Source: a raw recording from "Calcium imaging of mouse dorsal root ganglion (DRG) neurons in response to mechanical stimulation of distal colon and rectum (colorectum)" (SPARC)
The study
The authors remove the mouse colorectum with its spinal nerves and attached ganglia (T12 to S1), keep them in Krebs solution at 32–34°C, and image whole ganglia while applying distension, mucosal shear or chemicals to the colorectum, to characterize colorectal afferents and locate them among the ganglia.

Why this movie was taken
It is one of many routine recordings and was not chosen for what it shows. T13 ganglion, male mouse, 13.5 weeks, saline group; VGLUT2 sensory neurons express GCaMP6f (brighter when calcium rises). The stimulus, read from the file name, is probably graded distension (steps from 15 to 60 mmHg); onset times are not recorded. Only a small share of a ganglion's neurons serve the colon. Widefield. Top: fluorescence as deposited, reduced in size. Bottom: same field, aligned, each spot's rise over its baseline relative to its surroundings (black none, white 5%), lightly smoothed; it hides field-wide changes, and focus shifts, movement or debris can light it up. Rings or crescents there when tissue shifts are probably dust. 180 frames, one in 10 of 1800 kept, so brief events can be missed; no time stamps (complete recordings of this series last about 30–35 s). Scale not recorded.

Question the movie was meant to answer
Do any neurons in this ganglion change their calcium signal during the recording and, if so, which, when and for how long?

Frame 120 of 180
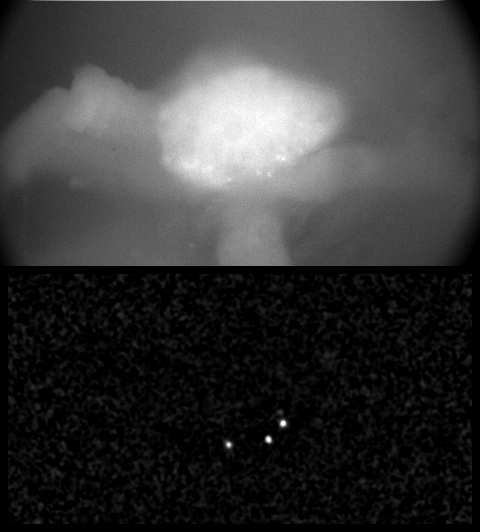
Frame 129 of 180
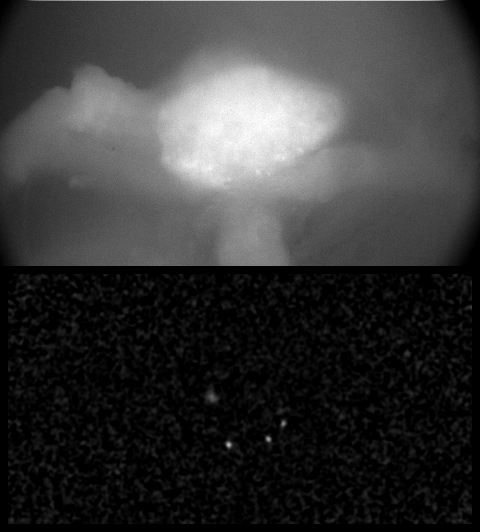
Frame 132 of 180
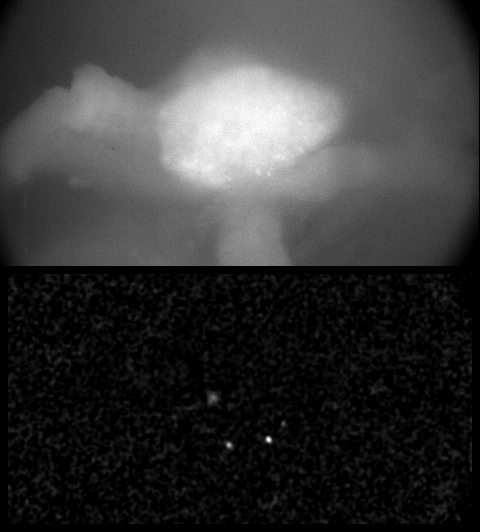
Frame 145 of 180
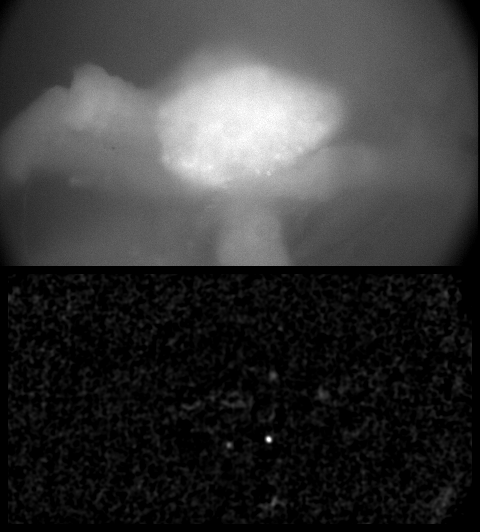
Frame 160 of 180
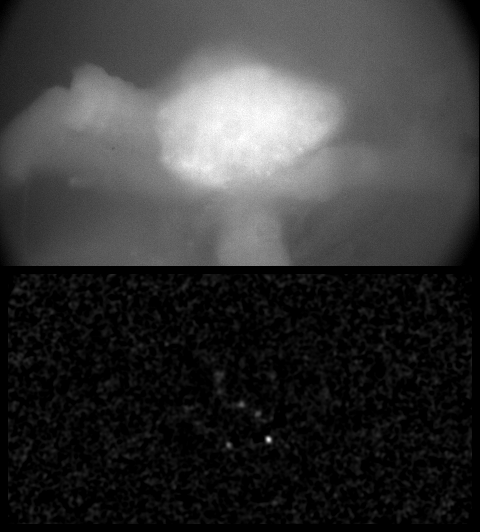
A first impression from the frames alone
One neuron's calcium waxes and wanes almost rhythmically, with lengthening cycles. Seen: this neuron is bright near frames 120-123, 132-133, 144-145 and 159-160. It is weaker at 128-129, 139 and 154, then fades by 169-174. Peaks are about 12, 12 and 15 sampled frames apart, roughly 2 to 3 s if the recording ran its usual 30-35 s. The notes describe each dip separately but do not call the series a rhythm. Inference: spike bursts recur at a near-regular interval that lengthens before stopping, as an intrinsic burster or a slowly adapting afferent might do. A rhythmic input from the gut wall is another possibility. The tissue shifts slightly from about frame 130, and a perfusion pulse could produce a similar beat, so the rhythm needs checking.

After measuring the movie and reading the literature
One gut-ganglion neuron brightens repeatedly; rhythm unproven
One sensory neuron in a ganglion still connected to the gut brightens and partly dims four times in about eight seconds, but four bumps are too few to show a rhythm, and in another recording the same spot does it about half as fast.

What could not be tested comes first: there is no pressure log, unstimulated baseline, nerve block or spike record, and nine of ten original frames are missing. Cause and mechanism therefore remain open.

The first reader saw something real, in one neuron. A small cell on the lower margin of this T13 ganglion begins to brighten at about frame 115 and then has four bumps, near frames 121, 133, 143 and 159. They rise 4 to 7% over rest and fall to about 3% between. They are in the fluorescence as deposited, with or without alignment. None of 467 overlapping control spots matched them. Three bumps are clear and the fourth is weak: four survived in only 812 of 2000 noise resamplings. Fitted brightness also varies with fitted position, so motion may add a little.

The rhythm is not shown. Three intervals of about 12, 11 and 16 frames are no more regular than chance allows, and there is no periodic peak beyond red noise (p = 0.73). These tests are weak with so few cycles. The cycles do not steadily lengthen, as the second is not longer than the first. The same spot repeats in the only other movie of its layer, peaking at frames 5, 26 and 50. Its pace is about half as fast, which argues against a fixed clock. Against my reading, spacing within each train is fairly even (variation 0.17 and 0.07), so a burster of changing pace is not excluded.

Tissue or field shifts mark similar 29-frame epochs in all three distension movies; the two shear movies lack these. They probably are the 5-s pressure steps of the protocol. Three of the cell's four onsets fall at their edges. That match was found after looking, the cell starts before the edge, and the burst at 143 has none. Across all active cells, 5 of 27 onsets in the main movie fall near edges where 6.0 are expected.

The best account is an ordinary one: one sensory neuron with repeated firing episodes at no fixed pace, possibly influenced by distension. Firing is inferred from the indicator. Whether the episodes are spontaneous is untested. The nearest paper that I opened, PMC11017743, already describes spontaneous transients in single DRG neurons. The parts I read of the source paper do not discuss repeated bursts, though its Figure 6 may show similar traces. What remains is one cell in two recordings, too little for a finding.

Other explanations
1. Bursts timed by distension edges (about 20%). FOR: 3 of 4 onsets (119, 131, 158) lie within 1.5 frames of inferred edges at 120, 131, 159; random frames p 0.009. AGAINST: found after the fact; sliding the train gives three hits at 2 of 40 positions, the real one included; the cell starts at 115, before the edge; the 143 burst has no edge; it ignores earlier edges; bursts recur in lyr1_3 without a matching shift; no excess over all active cells.
2. Intrinsic burster with a variable or slowing period (about 6%). FOR: trains recur in the same cell, fairly regular within each. AGAINST: no periodicity beyond red noise; spacing doubles between movies. Untested by membrane recording.
3. Rhythmic gut contraction or perfusion beat (about 5%). FOR: the methods passages read for PMC7991386 list no muscle relaxant, while the 2019 dissection solution had nifedipine. AGAINST: no 12-frame beat seen in displacement; most active cells do not share the timing. One neighbour (x 258, y 171) correlates 0.66 over frames 129-170, but -0.03 over 118-165 with an annulus excluding other cells.
4. Movement, frame jumps or overlapping cells (about 4%). FOR: half-pixel jumps fill frames 92-168; widefield mixes depths; position correlation above. AGAINST: jumps far outnumber bumps, controls flat, the spot repeats in a movie with few jumps.

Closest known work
Nearest as an event: PMC11017743 (opened): spontaneous calcium transients in single DRG neurons, mostly stopped by lidocaine on the nerve; about 10% of control neurons scored active. Same: irregular single-cell DRG transients. Differs: in vivo L4, GCaMP6s, limb inflammation, proven to be nerve-driven.
Nearest as preparation: PMC7991386 (opened): same organ, indicator and stimuli; no repeated waves discussed in the parts read.
PMC6513768 (opened): lumbosacral version, transients matched to action potentials; nifedipine in the dissection solution.
PMC12140901 (opened): clustered firing of adjacent injured cells with vessel movement; shared firing is not what is seen here.
PMC3791392 (opened): stretch-activated firing of colonic endings, muscle paralysed.
Left as new: only that one T13 cell does this in two recordings at different pace; no new phenomenon.

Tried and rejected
Motion, neuropil, focus and display as main cause: rejected, with small motion contributions left open. Lagged displacement correlation (r up to 0.64 at 4-5 frames): over four slow bumps, weak in lyr1_3 (at most 0.30 in size); not accepted as cause but not explained. Edge-locking over all cells: no excess in any movie. A shared 12-frame wave among three lyr2_2 cells after the 130 step: correlations 0.04, 0.15, 0.46, inside the control range -0.49 to 0.55; dropped. My first shift trace holds half-pixel jumps that the field edge shares, perhaps from stabilisation before deposit (inferred).
Could excerpting have made it? Keeping 1 frame in 10 hides single spikes and blurs peak times to a frame or so; decay over about 6-11 frames makes an aliased faster flicker unlikely, and field-wide flicker would show in controls. Baseline processing in the lower panel did not create the bumps: they are in the upper panel. Widefield projection could merge two cells; not excluded.

